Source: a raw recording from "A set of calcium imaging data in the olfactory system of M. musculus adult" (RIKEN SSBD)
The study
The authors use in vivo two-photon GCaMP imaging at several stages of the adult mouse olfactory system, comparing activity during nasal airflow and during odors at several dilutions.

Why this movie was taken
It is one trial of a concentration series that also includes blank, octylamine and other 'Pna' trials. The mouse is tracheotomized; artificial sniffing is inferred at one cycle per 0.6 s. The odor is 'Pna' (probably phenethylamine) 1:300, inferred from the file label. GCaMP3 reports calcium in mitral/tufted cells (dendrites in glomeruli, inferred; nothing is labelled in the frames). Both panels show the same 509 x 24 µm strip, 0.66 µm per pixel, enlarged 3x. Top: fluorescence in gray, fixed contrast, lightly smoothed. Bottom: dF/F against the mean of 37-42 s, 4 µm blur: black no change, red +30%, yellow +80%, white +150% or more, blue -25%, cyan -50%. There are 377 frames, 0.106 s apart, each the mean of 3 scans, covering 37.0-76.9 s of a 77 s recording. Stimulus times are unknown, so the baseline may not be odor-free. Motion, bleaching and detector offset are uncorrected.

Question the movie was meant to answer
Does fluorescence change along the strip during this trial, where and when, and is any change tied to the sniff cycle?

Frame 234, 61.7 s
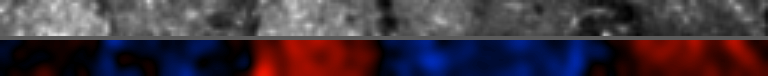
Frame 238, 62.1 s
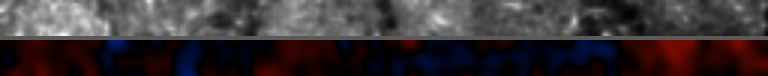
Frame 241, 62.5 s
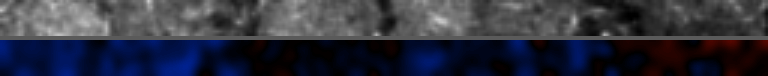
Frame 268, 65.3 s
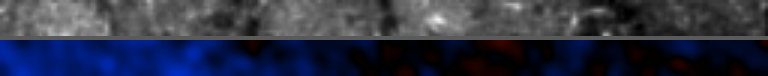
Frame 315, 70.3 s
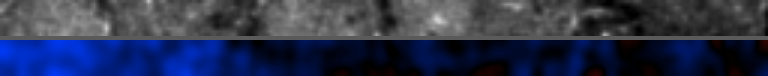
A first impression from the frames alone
Nine undiminished odor bursts, then no airflow response: hard to explain by simple adaptation. Seen: crests hold at about 66-68% through 60.8 s with no decline. After clearance the tufts sit 3-5% below baseline with a swing below 0.5%, against 2-3% before the odor, for about 8 s. The blank keeps the swing. When airflow stops near 70 s this glomerulus barely moves, so its airflow drive was already gone. Inference: ordinary receptor adaptation should probably also weaken the bursts, unless the odor drive saturated. Selective loss of weak mechanical or airflow responses, local inhibition outlasting the odor, or residual odor occupying the receptors would fit. Other work reports that receptor neurons can use the same transduction cascade for mechanical and odor signals, so a change in receptor gain could affect weak inputs more.

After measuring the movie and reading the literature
After an odor, one glomerulus follows airflow less
In one mouse's olfactory bulb, the spot most strongly driven by an odor followed the rhythm of plain sniffed air much less for at least six seconds after the odor, in 3 of 3 trials with that odor, and lost it completely in one of them, while spots to its right kept most of theirs.

The tests that would name a mechanism are missing: no odor is given in the post-odor window, sensory terminals are not imaged here, and airflow stops too soon to time recovery. What follows is one animal, one trial per condition.

Between odors, glomeruli in this strip brighten with each artificial sniff of clean air. The central one does so weakly, 2.5-3%, but well above noise. The odor at nominal 1:300 drives nine sniff-locked crests; the first three grow, the last six form a plateau. Afterwards the swing is 0.27% against noise of 0.31%, and the level (-5.3%) matches that with no airflow rhythm (-4.7%). The post/pre ratio is 0.01 (95% CI -0.17 to 0.27), independent of window start, with no frequency shift. The observation is confirmed. Averaging three scans per frame dampens the rhythm equally throughout and cannot cause this.

It repeats as a reduction in 3 of 3 Pna trials (0.01, 0.33, 0.35) and not in the one blank (1.16); complete loss is 1 of 3. Right-hand neighbours keep 72-96% in all three, so airflow did not fail.

Several measurements limit the claim. Left-hand neighbours also weaken after every odor (0.47-0.75), and in Pna 1:100 the central glomerulus is not clearly below one of them. Loss does not follow concentration. Octylamine suppresses the central glomerulus and still weakens its later swing (0.55), and it abolishes the swing of two neighbours it never excited (0.11, 0.05). There, a lingering response in the far-right glomerulus makes lasting lateral inhibition or residual odor plausible. Removing neighbour signals leaves the 1:300 loss intact but makes 1:100 less convincing (1.20 to 0.77%); the same correction halves the blank too, so it is not a clean test.

The interpretation is partly supported. Undiminished bursts were said to be hard to reconcile with adaptation. But crests reach nearly the same plateau, 62-67%, at three nominal dilutions spanning 81-fold. Input is probably saturated, which would hide a loss of sensitivity that weak airflow drive reveals. Ordinary adaptation, M/T afterhyperpolarization and local inhibition all remain possible. Selective loss of a mechanical response is untested.

The nearest paper opened, PMC13066794, reports inverted, persistent post-odor activity in mouse mitral/tufted glomeruli. PMC8474650 reports output adaptation over 6 s gaps. What remains is the readout: an odor aftereffect seen as weakened clean-air sniff drive in one glomerulus relative to neighbours. The probable source, Iwata et al. 2017, could not be opened and may show it. I score it as a new case of a known kind, modest in interest.

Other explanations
1. Adaptation of sensory neurons sharing one cascade for airflow and odor, hidden by saturated odor drive (about 30%, within the best explanation). For: equal plateaus over a nominal 81-fold range. Against: no dose order; C also weakens after octylamine, which did not excite it. Untested: axon terminals.

2. Lateral inhibition outlasting the odor (about 20%). For: D is silent while E stays raised (+24 to +61%) after octylamine; C weakens then too. Against: after Pna, D recovers at once while C does not.

3. Residual odor in the nose (about 10%). For: E decays slowly after Pna (+31% at 61.6 s, about 0 by 65 s in 1:300) and stays up after octylamine. Against: an agonist should hold C above baseline, but it falls to or near the floor; loss not worst at 1:100. A still-occupied desensitized receptor is not excluded.

4. Separate mechanical pathway lost with odor sensitivity spared (about 5%): untested, no odor in the window.

5. Motion, focus, bleaching, display or averaging (about 3%): shift at most 0.15 px, correlation 0.985, blank normal, two panels agree. Each frame averages 3 scans (0.106 s), which dampens a 0.6 s rhythm equally before and after and in all glomeruli, so cannot make a loss in one. The 37-42 s baseline is common to both windows. The excerpt ends at 77 s and airflow at 70 s, so recovery time cannot be measured.

6. Light or neuropil signal spilling from neighbours. Regressing B and D out of C leaves 2.03% swing before odor and 0.30% after in 1:300, so the loss stands; in 1:8100 the pre-odor 2.76% falls to 0.32%, so what swing seemed to survive there may be spillover, and in 1:100 0.77% from 1.20%, where the loss is weak after correction. In the blank this correction also halves C, 1.53 to 0.74%, so it is not a clean test.

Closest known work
Nearest, opened: PMC13066794, two-photon imaging of mitral/tufted glomerular dendrites in awake mice. Population activity after odor offset is inverted relative to the odor response and persists; authors favour intrinsic adaptation and local inhibition. Same: cell type, signal, sign and seconds-long duration. Left as new: reading the aftereffect as loss of clean-air sniff-locked swing, under controlled sniffing, in one glomerulus relative to its neighbours, with a no-airflow reference level.

PMC8474650 (opened): M/T output adapts to repeated odor with 6 s gaps while input is relatively stable. Differs: tests odor, not clean air.

PMC8059884 (opened): suppressive M/T calcium responses nearly always match reduced glutamate, favouring an input-side cause. Differs: not a post-odor airflow test.

PMC6597857 (opened): artificial inhalation; some tufted cells respond to clean air. Clean-air data were taken late after odor, skipping this window.

PMC7335155 (opened): antagonism in sensory neurons; a lead only. PMC12506969 (opened): airflow sensing in the bulb; no post-odor loss in passages read. PMC3578271 (opened): OFF and inhibited juxtaglomerular cells. PMC6596515 (airflow patterns in the bulb): not available.

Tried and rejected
- Swing equally absent before odor: rejected.
- Swing vanishing late in the blank: rejected, ratio 1.16.
- Shifted sniff frequency, second harmonic or choice of window: rejected for Pna 1:300.
- Motion or focus: rejected.
- Airflow failing after odor: rejected by D and D2 in 3 of 3 Pna trials.
- Gray clipping making the crest plateau: rejected, the lower panel shows it too.
- Loss scaling with concentration: not found.
- Loss needing excitation: rejected by D/D2 in octylamine.
- Loss confined to C: rejected, A and B weaken too.
- Spillover as full cause: not for 1:300; unresolved in 1:100 and 1:8100.
- Last literature search on cross-adaptation was refused by the limit.

